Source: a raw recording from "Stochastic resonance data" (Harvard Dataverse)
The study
The authors patch-clamp isolated rabbit sinoatrial node (heart pacemaker) cells in current clamp (perforated patch), inject sine-wave or noise currents of different amplitudes, and image calcium, to examine the role of stochastic resonance in these cells.

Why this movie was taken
It is one of forty recordings made with noise at various amplitudes; some may be repeat trials on one cell. No stimulus for 0-10 s (frames 1-250, its own baseline); 25 pA white-noise current through the pipette for 10-20 s (frames 251-500). Timing is inferred from the protocol and voltage trace. No drug is listed; voltage is not shown. Top: calcium indicator fluorescence (dye not recorded), grey, fixed contrast. Bottom: same field as smoothed dF/F, black 0 to white 1.60, relative to each pixel's slowly varying 25th percentile; movement or focus shifts also show here. 500 frames, 40 ms each, each averaging 16 camera frames (400 per second, inferred), binned 2x2, so faster events are blurred. Separate before-noise and during-noise files were joined, so a jump there may be an artefact; the depositors may have filtered in time. Horizontal steps or a fine background grid are probably camera artefacts. Pixel size unknown; other cells or debris may be in view.

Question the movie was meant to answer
What calcium activity, if any, does the cell show without stimulus, and does its timing, size or location differ during noise injection?

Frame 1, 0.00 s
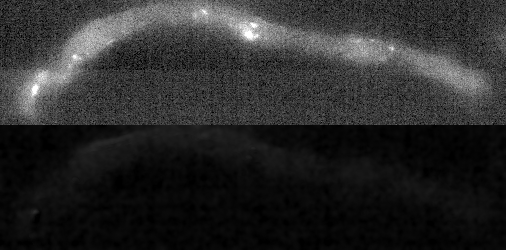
This is a single pacemaker cell from the rabbit sinoatrial node, a long, thin, curved spindle loaded with a calcium indicator. In such cells, known from other work, two oscillators are coupled. Ion channels in the surface membrane, including HCN and calcium channels, drive the diastolic depolarization, while ryanodine receptors on the sarcoplasmic reticulum spontaneously release small local packets of calcium. Sodium-calcium exchange turns that release into inward current, helping the membrane reach threshold; the action potential then triggers a cell-wide calcium transient, and SERCA refills the store. Cells that fail to reach threshold can stay dormant, with local releases only. The experiment asks whether noisy current can help a cell like this to fire or change its rhythm.

No current is being injected yet, and the cell is near its resting calcium level: dF/F is only barely above zero, as a faint, diffuse haze along the body with no discrete release site or wave. That haze could be the tail of an earlier transient, a slow drift in calcium or slight movement. The intense spots along the cell hardly appear in dF/F, so they are probably dye held in organelles rather than active release. The smooth oval swelling toward one end may be the nucleus. One frame cannot tell whether the cell is beating or dormant.

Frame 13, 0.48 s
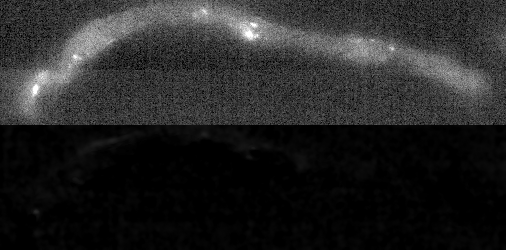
Without any injected current, the cell releases calcium at one point and then fires a beat. At 0.12 s a small, discrete patch lights alone midway along the segment between the oval swelling and the nearer tip, about 80 ms before the upstroke. It is probably a ryanodine-receptor release in late diastole, which could feed exchanger current, though it does not prove that it triggers the beat. Calcium is still near rest elsewhere at 0.16 s, high from end to end by 0.24 s (dF/F averaging about 0.7), partly cleared at 0.32 s and almost back to baseline by 0.40 s. A rise this nearly synchronous along such a long cell fits an action potential opening L-type calcium channels and triggering ryanodine receptors throughout, rather than a slow wave from that point. SERCA and sodium-calcium exchange probably drive the fast decline.

The cell also twitches: at 0.32 s dF/F is raised along the concave edge and dark beyond the convex edge, so the brightest rim there is partly movement. The intense spots stay dark in dF/F, supporting trapped dye, although displacement contributes.

The opening haze resembles the tail at 0.40 s, so it was probably the end of an earlier beat, hinting at a cycle near 0.4 s. The cell is not dormant.

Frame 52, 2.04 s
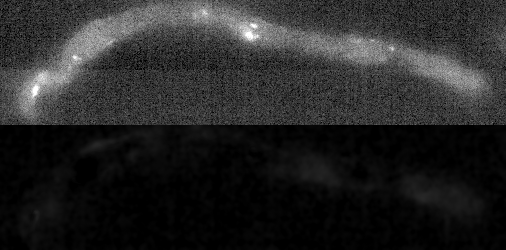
Still unstimulated, the cell fires three beats, with upstrokes near 0.64, 1.09 and 1.59 s (cycles of 0.44-0.50 s), and begins a fourth near 2.05 s. The beats differ in size: mean dF/F peaks at about 0.57, 0.90 and 0.61, and shortening is nearly three times stronger on the middle one. Total calcium signal changes as well as peak height, so frame timing cannot explain it; the amount the store releases probably varies from beat to beat. In other cardiac cells such variation arises when release sites have not fully recovered or refilled.

Ryanodine-receptor clusters also release locally in late diastole. At 0.56 s the same point between nucleus and nearer tip that lit at 0.12 s lights alone, again about 80 ms before the upstroke. At 2.00 s a different patch leads, between the central bright spots and the nucleus; by 2.04 s it is broader and fainter and the tip segment has joined. Exchanger current from these releases could help the membrane reach threshold, though voltage is not shown.

At 1.60 s the oval swelling lags the cytosol, then nearly catches up by 1.68 s, supporting a nucleus filled by diffusion. The streak along the convex edge is probably movement.

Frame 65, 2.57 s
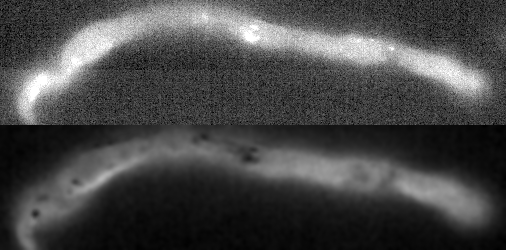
The cell completes a large spontaneous beat and then fires a much smaller one, so it is pacing itself without injected current but not releasing the same amount each time. The local releases at 2.00-2.04 s are followed by a cell-wide transient that is high by 2.08 s, peaks at 2.12 s (mean dF/F about 0.94), is much reduced by 2.20 s and nearly gone by 2.32 s. The order fits local release helping the membrane to threshold, but does not prove it. The cell contracts strongly, with dark voids outside its convex edge, so the brightest dF/F there is partly displacement.

At 2.44 s a patch returns between the central spots and the nucleus, where one led at 2.00 s, and by 2.48 s the arch and tip segment have joined, so these are probably recurring ryanodine-receptor release regions. At 2.57 s calcium is high throughout and at its peak, yet reaches only about 0.58, with the nucleus slightly behind. The voids are absent, probably because less calcium reaches the myofilaments and because the twitch lags. The store may still have been recovering from the large beat, giving large-small alternation. Beat spacing is about 0.47 s.

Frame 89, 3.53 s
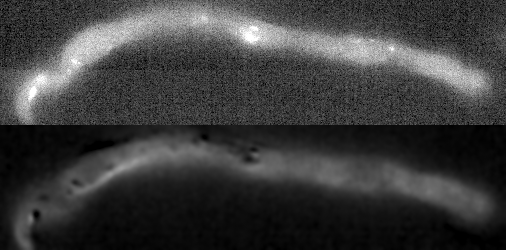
Still without injected current, the cell fires a large beat near 2.99 s and a small one near 3.46 s, keeping a cycle of about 0.47 s. Since 0.64 s the beats have run small, large, small, large, small, large, small: mean dF/F peaks are about 0.5-0.6 and 0.9-1.0, with shortening three to four times stronger on the large ones. This is calcium alternation. Intervals hardly change with it, so an unequal rest between beats is not the obvious cause; in rabbit atrial cells, slow recovery of sarcoplasmic reticulum release after a large beat is a major contributor (PMC9855423).

At 3.05 s calcium is high from end to end and the cell is shortening. It has fallen to about a third by 3.13 s and is near baseline by 3.29 s, probably through SERCA and sodium-calcium exchange.

Local calcium then returns in separate places. Faint patches appear at 3.37 s in the thick limb and beside the nucleus; by 3.41 s the segment near the nearer tip has joined, and by 3.45 s it is the strongest part of a broader rise, which may include triggered release. At 3.53 s calcium is just past its low peak, and voids have reappeared as the cell shortens weakly.

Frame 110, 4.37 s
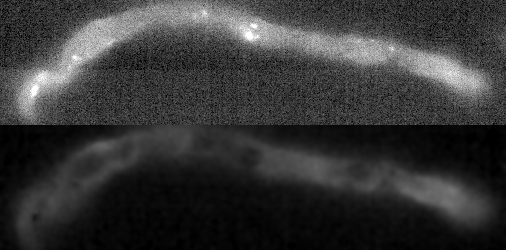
The cell paces through another full unstimulated cycle and starts the next, with upstrokes near 3.89 and 4.36 s, a spacing of about 0.46 s. The strict large-small alternation loosens: after the small beat at 3.46 s, this one reaches only an intermediate mean dF/F of about 0.63. Calcium climbs steeply along the whole cell between 3.89 and 3.93 s, is falling by 4.01 s as the cell shortens, and is nearly cleared by 4.09 s.

After a quiet diastole, a faint patch appears at the tipward end of the nucleus at 4.29 s. By 4.33 s calcium has risen between the central spots and the nucleus and in the segment toward the nearer tip, the same two places as at 2.00-2.04 s. By 4.37 s calcium is rising throughout and that tip segment leads, which fits release sites that recover and fire in late diastole. Whether they drive the beat or merely precede it cannot be told without voltage.

The nucleus lags again at 4.37 s, and so does a second oval in the thick limb, outlined at both 3.89 and 4.37 s but largely filled by 4.01 s. It may be a second nucleus, or another region with little release of its own.

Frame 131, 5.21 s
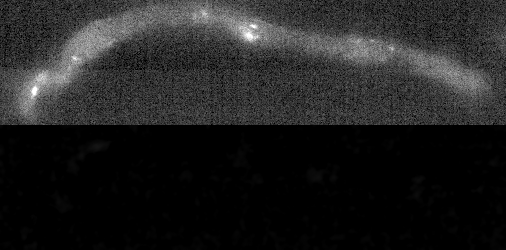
The cell completes two unstimulated beats, large at 4.36 s (mean dF/F peak about 0.86) and smaller at 4.82 s (about 0.59), so beat size still varies while spacing stays near 0.46 s. Between them, local calcium release is caught well before the upstroke. At 4.73 s one small, discrete patch lights midway along the segment between the nucleus and the nearer tip while the rest of the cytosol is near rest. It is the point that lit alone at 0.12 and 0.56 s, again 80-90 ms before the beat. By 4.81 s calcium is rising in several regions, including that segment, and by 4.85 s it is high everywhere. The repeat strengthens the case for a ryanodine-receptor cluster that recovers early, though not that it drives the beat.

The twitch follows calcium: voids along the convex edge become prominent only at 4.89 s, consistent with myofilaments responding after the rise. Calcium is mostly cleared by 4.97 s and quiet by 5.09-5.13 s.

At 5.21 s, late in diastole, very faint patches appear, clearest near the convex edge of the thick limb. That spot was also raised at 4.37 and 4.81 s, so it may be another release region, although slight movement could contribute.

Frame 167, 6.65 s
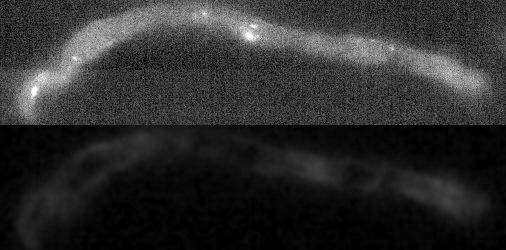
Still without injected current, the cell fires beats near 5.27, 5.71 and 6.18 s and enters the next near 6.66 s, with cycles of 0.45-0.47 s. These beats are similar in size (mean dF/F peaks about 0.67, 0.71 and 0.74), so the earlier large-small alternation has faded and release is for now more even. Calcium is high from end to end at 6.25 s while the cell shortens, falls substantially by 6.33 s and is almost cleared by 6.41 s.

The leading release site changes from beat to beat. At 6.09 s the recurring point midway between nucleus and nearer tip lights alone, about 90 ms before the upstroke. In the next diastole the thick limb shows signal first: a faint streak along its convex edge at 6.53 s, then a small, weak patch beside it at 6.57 s. Slight movement could produce the streak, but explains the patch less easily, so the patch is probably a local ryanodine-receptor release.

By 6.65 s calcium is rising faintly along much of the cell, strongest on either side of the nucleus. The nucleus and the second oval both lag again, consistent with regions that fill from surrounding cytosol. This broad rise could be merging local releases or the start of the triggered transient.

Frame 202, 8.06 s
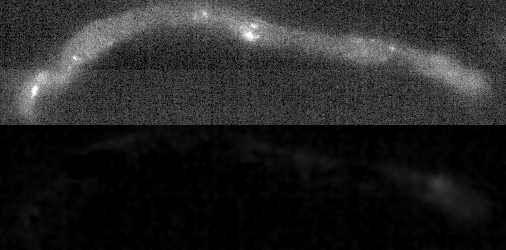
The cell keeps pacing without injected current, with beats near 6.66, 7.14 and 7.60 s and another beginning near 8.07 s, a spacing of 0.46-0.48 s. Transients shrink slightly over these three beats (mean dF/F peaks about 0.72, 0.67 and 0.54), and shortening at 7.70 s is correspondingly weak.

Local release leads from different places. At 7.05 s a patch lights in the arch, about 80 ms before the upstroke, while the rest of the cell is near rest; by 7.09 s the far end and tip segment have joined. At 7.58 s calcium is brightest at the recurring point midway between the nucleus and the nearer tip, with weaker patches between the central spots and the nucleus and around the second oval. By 7.62 s calcium is high throughout, with both ovals lagging. At 8.06 s a patch lights at that same point while most of the cell is near rest, so a ryanodine-receptor cluster there can recover and fire in successive cycles.

Calcium is mostly cleared by 7.78 s and reaches baseline by 7.86 s.

During quiet diastole a thin streak persists along the thick limb's convex edge, joined at 8.02 s by one beside the fixed central spots. This pattern suggests slow re-lengthening more than release at that edge.

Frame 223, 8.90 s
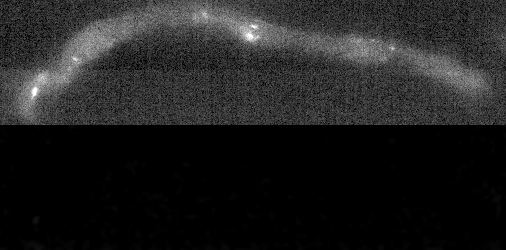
The cell follows the local release at 8.06 s with one of its largest unstimulated transients, then fires a much smaller beat. Calcium reaches a mean dF/F of about 0.92 near 8.14 s, with strong shortening, but the beat near 8.55 s peaks at only about 0.54. Because the two upstrokes are separated by an ordinary 0.48 s, incomplete recovery of release after the large beat is a likelier reason than an early beat, though store content is not measured.

The approach to the smaller beat is diffuse rather than focal. Only very weak, scattered signal appears by 8.50 s. At 8.54 s calcium is faintly raised in several stretches of both limbs, without the bright point seen in the segment near the nearer tip at 7.58 and 8.06 s. The ryanodine receptors there may therefore release visibly only on some beats, and a beat does not need a visible local release from that point.

At 8.58 s calcium is high throughout and a calcium-rich rim outlines the still-dim nucleus, which nearly matches the cytosol by 8.66 s, again fitting diffusion inward. Calcium is mostly cleared by 8.74 s and at baseline by 8.90 s, leaving the cell at rest, probably with its store refilling.

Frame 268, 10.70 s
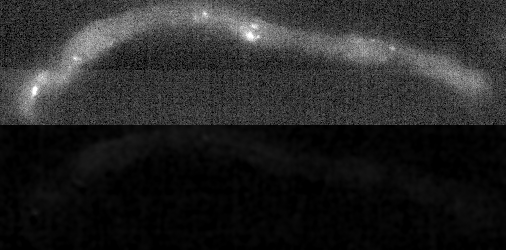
The cell keeps beating as noise current presumably starts at 10.00 s. Beats near 9.03, 9.48, 9.97 and 10.46 s span the switch with cycles of 0.45-0.49 s; the 9.97 s upstroke straddles the joined files without a visible break. Calcium again rises throughout, the cell shortens, and most calcium is cleared by 10.66 s. The weak haze at 10.70 s is probably the remaining tail.

Before the noise, a weak patch lights in the arch at 9.86 s, where one also preceded the 7.14 s beat. At 10.26 s that same arch point lights alone, brighter, about 0.2 s before the next upstroke and only 0.29 s after the previous one. It has almost faded by 10.30 s, when a weaker patch shows near the nearer tip. These are probably ryanodine-receptor releases that fail to spread, perhaps because neighbouring stores had not recovered. The site was active without noise, so what is new is its earliness, and one event cannot be credited to the noise.

Patches around the nucleus and in the thick limb at 10.42 s immediately precede the beat, much as before. At 10.46 s calcium leads from the central spots to the nearer tip.

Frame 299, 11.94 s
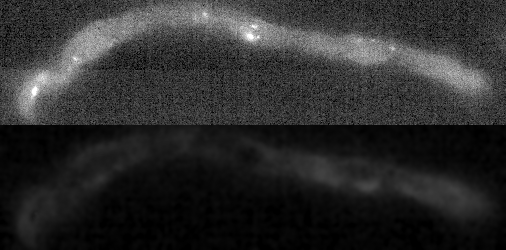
The cell keeps its own rhythm about 2 s into the presumed noise current, but its transients now differ sharply in size. The beat near 10.94 s is weak (mean dF/F peak about 0.43, barely any shortening), and the next, near 11.44 s, is twice as high (about 0.87) with strong shortening. Such contrast occurred without stimulus, so noise need not be its cause. The cycles ending at 11.44 and 11.95 s last about 0.50-0.51 s, slightly longer than any before noise.

The large beat follows a clear local release. A patch lights between the central spots and the nucleus at 11.30 s, brightens and broadens at 11.34 s, then fades as others appear beside the nucleus and in the tip segment. It is probably a ryanodine-receptor release with only limited spread.

At 11.54 s calcium is falling while the cell is shortened, so displacement exaggerates the concave-edge signal. It is nearly cleared by 11.70 s and reaches baseline by 11.78 s, so removal looks unchanged.

A faint patch at the tipward end of the nucleus at 11.82 s is gone by 11.86 s, possibly another failed release. At 11.90 s the recurring tip point lights, and by 11.94 s calcium is rising along the whole cell, with both ovals lagging.

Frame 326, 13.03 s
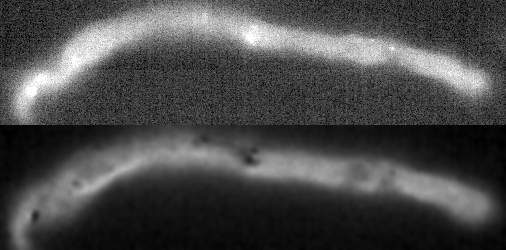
About 3 s into the presumed noise current, the cell is still pacing itself, but more slowly and with uneven release. Upstrokes near 11.95, 12.48 and 13.00 s give two cycles of about 0.52 s, against 0.44-0.50 s before noise. This could be an effect of the current, continued slow drift or ordinary variation.

The beat at 12.48 s is weak (mean dF/F peak about 0.43) although local release before it was not: the recurring tip point lights alone at 12.34 s and the region between the central spots and the nucleus joins by 12.42 s. More early local release therefore does not guarantee a larger transient; it may even leave some release sites unrecovered. At 12.55 s, as calcium falls elsewhere, one stretch of the thick limb near the arch stays brighter, possibly a late local release. Calcium is nearly cleared by 12.67 s and at rest by 12.75 s.

A small patch lights alone near the nearer tip at 12.79 s and is gone by 12.83 s, probably a brief release that failed to spread. At 12.99 s, patches in the tip segment, between the central spots and nucleus, and in the arch precede the beat. One frame later calcium is high everywhere, favouring an action-potential trigger over slow spread.

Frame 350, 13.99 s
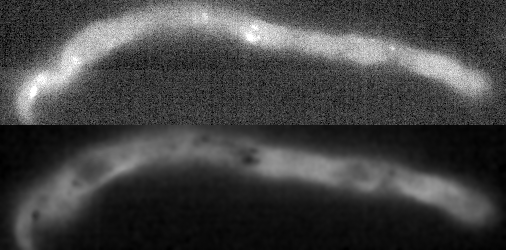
About 4 s into the presumed noise current, the cell fires its largest transient so far, then a small one. The beat begun near 13.00 s reaches a mean dF/F of about 0.88, with the greatest total calcium signal yet, and by 13.11 s the cell has contracted more strongly than in any earlier beat, its arch flattening toward the concave side. The next, near 13.48 s, peaks at only about 0.51, repeating the large-small pattern seen without stimulus. Recovery of release after a large beat probably limits the following one. Cycles return to about 0.48 s, so the slowing to 0.52 s did not persist.

At 13.51 s both ovals lag the cytosol, and the cell shortens one frame later. Calcium is mostly cleared by 13.63 s and near rest by 13.79 s, so SERCA and exchanger removal looks as fast as before. The thin trace lingering in the thick limb fits slow re-lengthening.

A patch lights in the segment near the nearer tip by 13.91 s while most of the cell is near rest, and faint calcium has spread to several regions by 13.95 s, strongest in that segment. It is high throughout at 13.99 s, too synchronous for slow spread from that segment alone.

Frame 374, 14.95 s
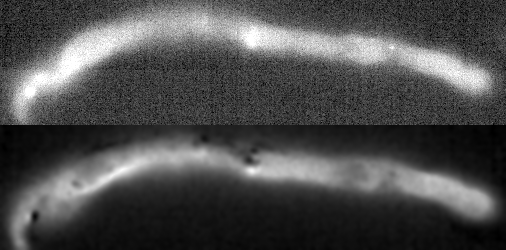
About 5 s into the presumed noise current, the cell is still pacing itself, with beats near 13.96, 14.43 and 14.91 s, spaced 0.47-0.48 s apart. Calcium is high at 14.47 s with both ovals mostly filled. The cell shortens at 14.51 s, calcium is largely cleared by 14.59 s and diastole is quiet from 14.71 to 14.83 s. No discrete early release is seen in that diastole, so noise is not evoking one in every cycle.

At 14.91 s calcium rises along much of the cell, outlining both ovals. One frame later it is high throughout and only the nucleus clearly lags, again fitting an action-potential trigger. This transient reaches a mean dF/F of about 0.83, against peaks of about 0.68 and 0.56 in the two before it. The rise is visible in the tip segment as well as in the arch, so it is not only movement, although blurred fixed spots show that displacement exaggerates the concave rim. A larger store release after a smaller beat is the likely reason, and since similar swings occurred without stimulus it need not be a noise effect.

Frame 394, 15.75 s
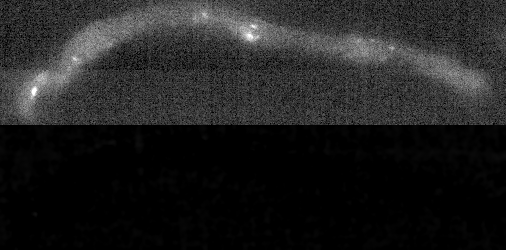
About 6 s into the presumed noise current, the cell recovers from the large beat at 14.91 s, fires a smaller one near 15.42 s and returns to rest. The cycle between them lasts about 0.50 s, at the long end of its unstimulated range, and the transient peaks at about 0.56 against 0.83, again large then small.

One small, faint patch lights at 15.31 s midway along the segment between the nucleus and the nearer tip, while the rest of the cytosol is near baseline. It is probably a local ryanodine-receptor release. The same point lit at 0.12, 0.56, 4.73 and 6.09 s without stimulus, so noise need not be its cause. By 15.39 s weak signal has spread to several regions on both sides of the nucleus and in the thick limb.

Calcium is high throughout at 15.47 s with the nucleus largely filled. The cell shortens most clearly at 15.51 s, as calcium is already falling; it is mostly cleared by 15.55 s and near rest at 15.71-15.75 s. Removal therefore looks as fast as before, leaving a quiet diastole in which the store is probably refilling.

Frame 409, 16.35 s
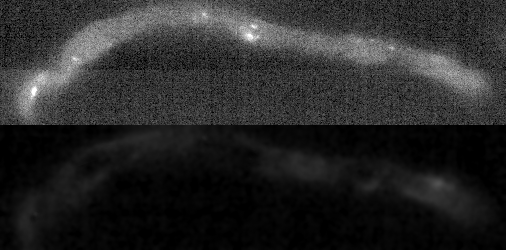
About 6.4 s into the presumed noise current, the cell has completed another beat and started the next from a familiar site. At 16.35 s calcium is rising faintly in several regions, brightest at a small point midway along the segment between the nucleus and the nearer tip. That is the point seen before noise at 7.58 and 8.06 s, so probably the same ryanodine-receptor cluster is releasing, and the noise has not abolished its activity.

In the preceding beat, patches between the central spots and the nucleus and in the tip segment appear at 15.83 s, and by 15.87 s calcium is rising along the whole cell, with both ovals lagging. The transient is modest (mean dF/F peak about 0.58). It is high throughout at 15.95 s as the cell shortens, much reduced by 16.03 s and near rest by 16.15 s, so removal looks unchanged. Upstrokes near 15.42, 15.87 and 16.36 s give cycles of 0.46 and 0.49 s. Only weak local signal precedes the second of these, first near the nearer tip at 16.27 s and then in the arch and between the central spots and nucleus at 16.31 s, regions already active without stimulus.

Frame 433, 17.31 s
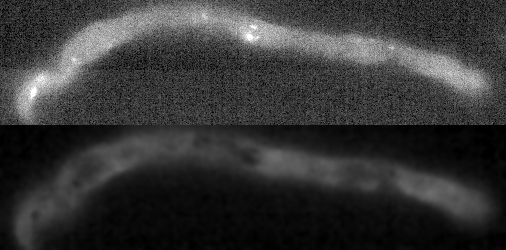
About 7.3 s into the presumed noise current, the cell completes two beats, near 16.36 and 16.81 s, and starts a third near 17.30 s, with cycles of 0.45-0.49 s. Transients are shrinking (mean dF/F peaks about 0.68, then 0.54). Both ovals lag in the rising phases at 16.83 and 17.31 s. The cell shortens at 16.91 s, and calcium falls quickly to a trace by 16.99 s and baseline by 17.07 s, so removal still looks unchanged.

Local calcium then reappears at separate places in sequence. A small patch lights alone near the junction of arch and thick limb at 17.15 s and is gone by 17.19 s, probably a release that failed to spread. At 17.19 s another appears between the central spots and the nucleus, broadening by 17.23 s, when the recurring point near the nearer tip lights strongly. These last two regions also preceded unstimulated beats at 2.00-2.04 and 4.33 s, so noise has not obviously relocated release. The separate starts suggest independent ryanodine-receptor clusters recovering at different times rather than one travelling wave.

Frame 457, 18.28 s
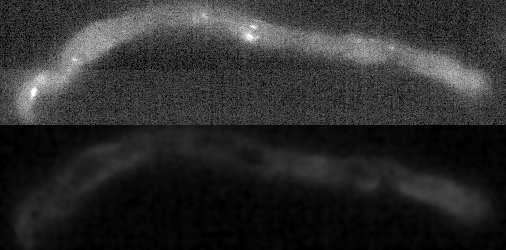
About 8.3 s into the presumed noise current, the cell goes from one of its weakest beats to one of its strongest. The transient begun near 17.30 s reaches a mean dF/F of only about 0.40, with little shortening. The next, near 17.76 s, reaches about 0.82, carries more than twice the total calcium signal and shortens the cell strongly. The contrast is as clear in the tip segment, where movement is smaller, as in the arch, so it is probably a real difference in released calcium. A store spared by the weak beat and better recovered release sites could explain it.

The recurring point midway between nucleus and nearer tip lights alone before both the strong beat (17.72 s) and the next (18.20 s), so the same ryanodine-receptor cluster probably fires in successive cycles. By 18.28 s calcium rises along the cell, strongest in that segment, with both ovals lagging.

The strong beat comes slightly early: the cycles before and after it are 0.46 and 0.52 s. That is modest jitter, not proof of a noise effect.

Calcium falls to a faint level by 17.96 s. The last traces, at 18.04-18.12 s, sit in the two ovals. Slow emptying as well as slow filling strengthens the case for nuclei exchanging calcium by diffusion.

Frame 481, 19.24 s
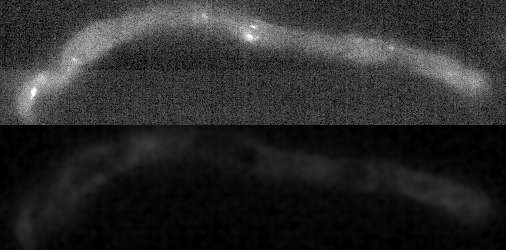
About 9.2 s into the presumed noise current, the cell completes a weak beat (near 18.28 s, mean dF/F peak about 0.43) and a stronger one (near 18.77 s, about 0.72), then starts the next with a different region leading. At 19.24 s calcium rises faintly along the whole cell, slightly strongest in the arch, at the place that lit alone at 7.05, 9.86 and 10.26 s. At 18.28 s the segment near the nearer tip led instead. Very weak patches near the central spots and in that tip segment at 19.12-19.16 s are barely above noise, but may be small releases before this rise. The leading ryanodine-receptor cluster probably varies with local recovery, as it seemed to before noise.

Cycles of 0.49 and 0.47 s show that the early beat at 17.76 s did not shift the rhythm lastingly. Calcium is high throughout at 18.84 s, shortening peaks within about a frame of it, and only a trace remains at 19.00 s. Calcium removal shows no clear noise effect at this frame rate, while beat size still swings between weak and strong.

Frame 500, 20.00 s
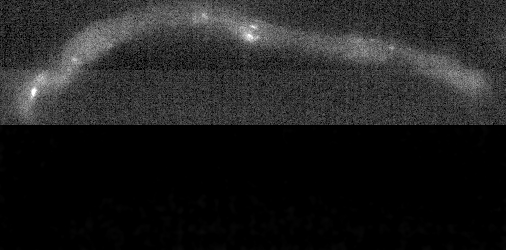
The cell fires two last beats under the presumed noise current, still on its own schedule, and ends at rest. The second is its weakest of the recording. Upstrokes near 19.25 and 19.74 s are 0.49 s apart, but mean dF/F peaks at about 0.57 and then only 0.31, with less than half the average total calcium signal and hardly any shortening. Calcium still rises along the whole cell at 19.72-19.76 s, so an action potential probably triggered release everywhere, only less of it. It is falling at 19.80 s, a trace by 19.88 s and at baseline by 19.96-20.00 s. Faint patches at 19.64 s in the thick limb and near the nearer tip become several along both limbs at 19.68 s, just before the beat.

Overall, this cell paced itself throughout: cycles averaged 0.465 s before noise and 0.488 s during it, with slow lengthening already present. Transient size alternated irregularly between large and small in both halves, with wider swings in the right-hand, less mobile segments during noise. Local releases used the same regions, though isolated ones more than 0.12 s before a beat were clear only during noise. With one cell and one trial, none of this can be attributed to it, and a regularly firing cell cannot test rescue of dormant pacing.

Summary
This rabbit sinoatrial node cell paces itself throughout. In such cells, known from other work, membrane channels and local sarcoplasmic reticulum release together bring the membrane to threshold; the action potential then triggers release everywhere, and SERCA and sodium-calcium exchange clear the calcium. Voltage is not shown, so that sequence is inferred.

The cell fires an unbroken train of 42 cell-wide transients, 22 beginning before 10 s and 20 after. Calcium rises from end to end within one or two frames (1.56–1.60 s, 13.99 s), too synchronously for a slow wave. Shortening peaks within about a frame of the calcium peak, and calcium is mostly cleared within about 0.2 s of the upstroke. Transient size is far less regular than timing: large beats (mean dF/F near 0.9: 1.09, 2.05, 2.99, 8.07, 13.00, 17.76 s) are followed by beats of about 0.4–0.6, and shortening follows size. Many beats are preceded by patchy local release, often at one point between the nucleus and the nearer tip (0.12, 0.56, 4.73, 6.09, 8.06, 12.34, 17.72, 18.20 s), though the leading region varies. The cell ends at rest after its weakest beat (19.74 s, about 0.31).

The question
The movie answers partly. Without stimulus, it clearly shows regular whole-cell transients (0.20, 1.59, 4.82 s) and local diastolic releases (0.56, 2.00, 4.73, 7.05 s). During the presumed noise, whole-cell transients continue with the same extent and similar clearance, and local release uses the same regions.

Timing differs slightly: cycles average 0.465 s (SD 0.016) before and 0.488 s (SD 0.020) during noise, longest at 0.50–0.53 s between 11 and 13 s. Cycles were already lengthening slowly before noise, so the change cannot be attributed to it. Local releases that stand alone are similarly common in the two halves (about 10 of 22 diastoles before, 12 of 20 during), but clear ones more than 0.12 s before a beat were found in six noise diastoles (10.26, 12.79, 17.15 s, for example) and in none before. That count depends on the detection threshold and on longer diastoles.

Size alternates in both halves, with little change in the average. In the tip segment and beside the nucleus its beat-to-beat spread roughly doubles during noise, from about 11–14% to 22–25%; in the arch, where movement adds most, it does not clearly change. One trial cannot separate noise from run-down or chance, and a regularly beating cell cannot test rescue of dormant pacing.

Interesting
1. Transient size alternates. Each beat's total calcium tends to be opposite to the last one's (correlation about −0.6 in each half), most strictly from 0.64 to 3.5 s. Three other recordings from the same deposit had much steadier beats before noise (spread 2–6%), so imaging speed is not the cause. Slow recovery of sarcoplasmic reticulum release after a large beat, a major contributor in rabbit atrial cells (PMC9855423), is a plausible cause; movement exaggerates the swings in the arch. I am confident of the alternation, not of its cause. Voltage recording with a measure of store content would test it.

2. One point in the tip segment lights repeatedly, before and during noise, but not before every beat. It may be a ryanodine-receptor cluster that recovers early, with the leader changing as stores refill; an arch site also recurs (7.05, 9.86, 10.26 s). In rabbit cells the timing of many such releases together predicts cycle length (PMC3695077). Here recurrence is well supported, a pacemaking role is a guess. Faster imaging with simultaneous voltage, low-dose ryanodine and receptor staining could test it.

3. Two ovals fill late (4.37, 13.51 s) and empty late (18.04–18.12 s). They may be two nuclei receiving calcium by diffusion, as in rat ventricular cells, where the nuclear transient is delayed and decays slowly (PMC6373492). I am fairly confident for the clearer one, less so for the thick-limb oval. A DNA stain with fast confocal line scans would test this.

